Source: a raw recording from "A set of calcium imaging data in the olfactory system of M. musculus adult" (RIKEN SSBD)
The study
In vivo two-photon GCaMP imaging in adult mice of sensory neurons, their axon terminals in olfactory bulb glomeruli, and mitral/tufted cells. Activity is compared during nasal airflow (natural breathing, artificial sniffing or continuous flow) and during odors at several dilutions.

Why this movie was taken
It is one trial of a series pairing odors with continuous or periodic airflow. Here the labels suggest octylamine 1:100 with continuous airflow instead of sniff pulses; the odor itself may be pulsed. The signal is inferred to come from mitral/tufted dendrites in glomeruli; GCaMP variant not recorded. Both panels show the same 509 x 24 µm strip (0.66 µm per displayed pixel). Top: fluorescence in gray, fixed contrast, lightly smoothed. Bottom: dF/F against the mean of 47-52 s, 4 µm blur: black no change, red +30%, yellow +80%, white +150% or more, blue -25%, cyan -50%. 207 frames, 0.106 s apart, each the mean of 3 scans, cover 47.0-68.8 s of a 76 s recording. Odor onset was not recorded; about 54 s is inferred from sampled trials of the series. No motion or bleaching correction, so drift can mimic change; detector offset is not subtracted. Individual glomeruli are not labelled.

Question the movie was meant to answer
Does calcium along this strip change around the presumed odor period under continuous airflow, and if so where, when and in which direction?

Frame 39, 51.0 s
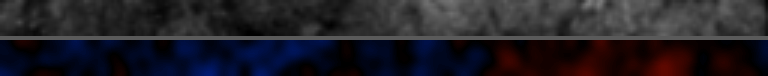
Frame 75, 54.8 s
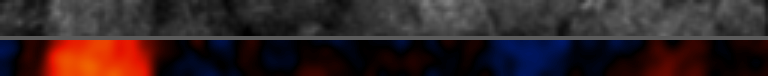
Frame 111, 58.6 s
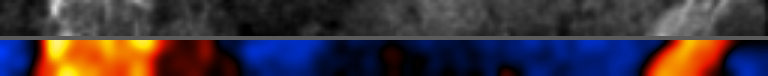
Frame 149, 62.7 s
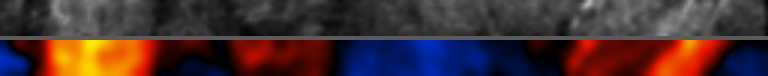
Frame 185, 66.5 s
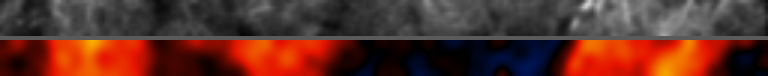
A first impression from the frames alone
A neighboring domain builds up while the first and central domains weaken. Seen: this domain is only slightly raised at 55.0-56.3 s, clearly raised at 57.6 and 58.7 s, and by 59.4-60.7 s it is about as strong as the weakening tuft beside it. It is low again by 61.3 s and shows little after-response. Fine crossing processes become visible there late in the period. It dips at 58.6 s and recovers by 58.7 s, so it appears to share the rhythm. Under the same presumed odor pulses, one domain therefore grows as two others decline. Inference: temporal summation of weak input, release from inhibition as its strong neighbor adapts, or slow accumulation of odor at a low-affinity receptor could cause this. The notes mention only weak rises beside the first glomerulus.

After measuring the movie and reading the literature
One glomerulus grows while its neighbors fade
During ten rhythmic bursts of activity in the odor period, one small odor-processing unit in a mouse olfactory bulb responded more strongly from burst to burst while strong units near it weakened, in all four trials of one imaged strip.

What is untested comes first: the cause. Sensory-terminal recordings, other dilutions or a block of inhibition would be needed, and none was available. One prediction I could test, earlier onset as effective odor concentration rises, was not met.

What is seen is solid but narrow: one domain, in one field and presumably one animal, growing in four of four trials. It fires a calcium burst on each of ten cycles about 0.6 s apart. In the main movie its peaks rise from +20% to about +60-80%, while the central domain falls from +177% to +34%, the right-hand domain from +316% to +112%, and the first glomerulus from a maximum of +283% to +150%. Across 32 bins of the strip only two adjacent ones, both in this domain, grow in every trial; about half or more fall. The early-to-late difference outlines a bounded tuft with two fine processes, the same each time. Contrary to the first reader, at matched phase it never equals the first glomerulus in the main movie.

Could processing have made it? Each frame averages three scans, giving under six frames per burst, so peaks could be sampled unevenly. Cycle means, insensitive to this, grow too, under five onset shifts. Growth also survives subtraction of nearby background and a mask from another trial. Gains of 0.37-0.64 exceed every pre-odor window (at most 0.19), although pre-odor rank correlations alone reached 0.93. The excerpt covers the bursts and starts 7 s earlier; strip imaging cannot show glomeruli outside it.

Under periodic airflow the first glomerulus bursts once, then stays near or below baseline with small residual bursts, while its neighbor bursts strongly and still grows. So scatter is not the source, and adaptation of that one neighbor is not a sufficient explanation.

Facilitating excitatory drive is my preferred explanation. Moran et al. 2021 (PMC8059884) saw facilitating and adapting glomeruli for the same odorant, with calcium following glutamate input; multisynaptic circuitry modestly increases adaptation (PMC8578712). Wider disinhibition remains possible: the domain is larger where the first glomerulus is suppressed. Pooled fluctuations do not oppose the strong domains, though one trial shows opposition to the first glomerulus. Against simple growth, it levels off from about burst 8 and troughs drift up slightly.

Trials are numbered 9-10 continuous and 11-12 periodic, so airflow and order may be confounded. The source article could not be read.

Verdict: a clean repeat-trial example of a facilitating glomerulus among adapting ones, a kind already in print; what is new is only this instance, and its mechanism stays open.

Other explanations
Disinhibition as other glomeruli adapt (about 30%): C and the right-hand domain decline in 4 of 4 trials while N grows, and N is larger in the two periodic trials, where G1 is suppressed. Against: under periodic flow G1 drops mainly at burst 2, so its adaptation alone does not explain later growth (it does drift slightly lower). C changes by -0.05 to -0.15 from bursts 5-6 to 9-10 while N gains 0.10 to 0.37. Detrended fluctuations in N do not oppose C, G1 or the right-hand domain when pooled (r +0.41, +0.13, +0.04), though single trials do (G1 r -0.49 in trial 10; right-hand -0.18 and -0.27 in 9 and 12). Weak test: 40 bursts, shared drive. Sources outside the strip untested.
Intrinsic or within-glomerulus facilitation of tufted cells (about 10%): not separable here from facilitating input.
Scatter or out-of-focus light from G1 (under 2% as the cause of growth): opposite trends, own morphology, growth survives local-background subtraction in 4 of 4. It may contaminate absolute values in the continuous trials.
Calcium or indicator accumulation (under 5% as sole cause): troughs mostly return close to baseline, but trough rho is +0.38 to +0.66 and troughs reach 0.39, so a small rising floor may contribute.
Motion, averaging or display (under 2%): see tests in the observation and report.

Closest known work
Nearest: PMC8059884 (Moran 2021, opened at passages). Glutamate onto mouse mitral/tufted cells over repeated inhalations is facilitating, adapting or suppressive, differing between glomeruli for the same odorant; in awake mice one field shows the most sensitive glomerulus adapting more at high concentration while others facilitate; dual-color calcium matches glutamate. Same: growing and adapting glomeruli coexist. Left as new: only the instance, octylamine, an immediately adjacent pair, and growth under both airflow labels.
PMC8578712 (opened at passages): blocking multisynaptic excitation (APV+NBQX) reduces adaptation or enhances facilitation across inhalations. Does not test release by a neighbor.
PMC4672005 (opened at passages): mitral/tufted spiking over successive sniffs shifts toward lower-concentration patterns; not glomerular imaging.
PMC6597857 (opened at passages): single artificial inhalations, designed to minimize adaptation.
PMC3610170 (opened at passages): mitral/tufted population dynamics; no such growing unit in the passages read.
PMC6768483 (opened at passages): sensory-input timing across bulb regions; no matching growth in the passages read.
PMC4585128 (not opened, abstract): habituation reflects reduced peripheral input.

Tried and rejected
Rejected as causes of growth: scatter from G1, motion (19), saturation (9), sampling phase of bursts (27, cycle means and onset jitter), recovery of a suppressed background (the suppressed region x 245-320 mostly stays at -0.3 to -0.5 with slight late recovery, 19; local-background subtraction keeps the growth, 27).
Results against or weak for my reading: latency advance not found (15); pooled burst-to-burst opposition expected of disinhibition not found (19); troughs drift up slightly (15); N plateaus from about burst 8 with non-monotonic steps; pre-odor windows reach rho 0.93 in trial 9 and 0.77 in trial 11, so rho alone is not proof and the case rests on gain, place and repetition (27). Subtracting a fitted G1 fraction was uninformative (coefficient 0.03 in continuous trials, negative in periodic ones, 27). Relative growth is smaller in periodic trials (late/early 1.45 and 1.73) than continuous (2.91 and 2.81) (19). Source article: not found.

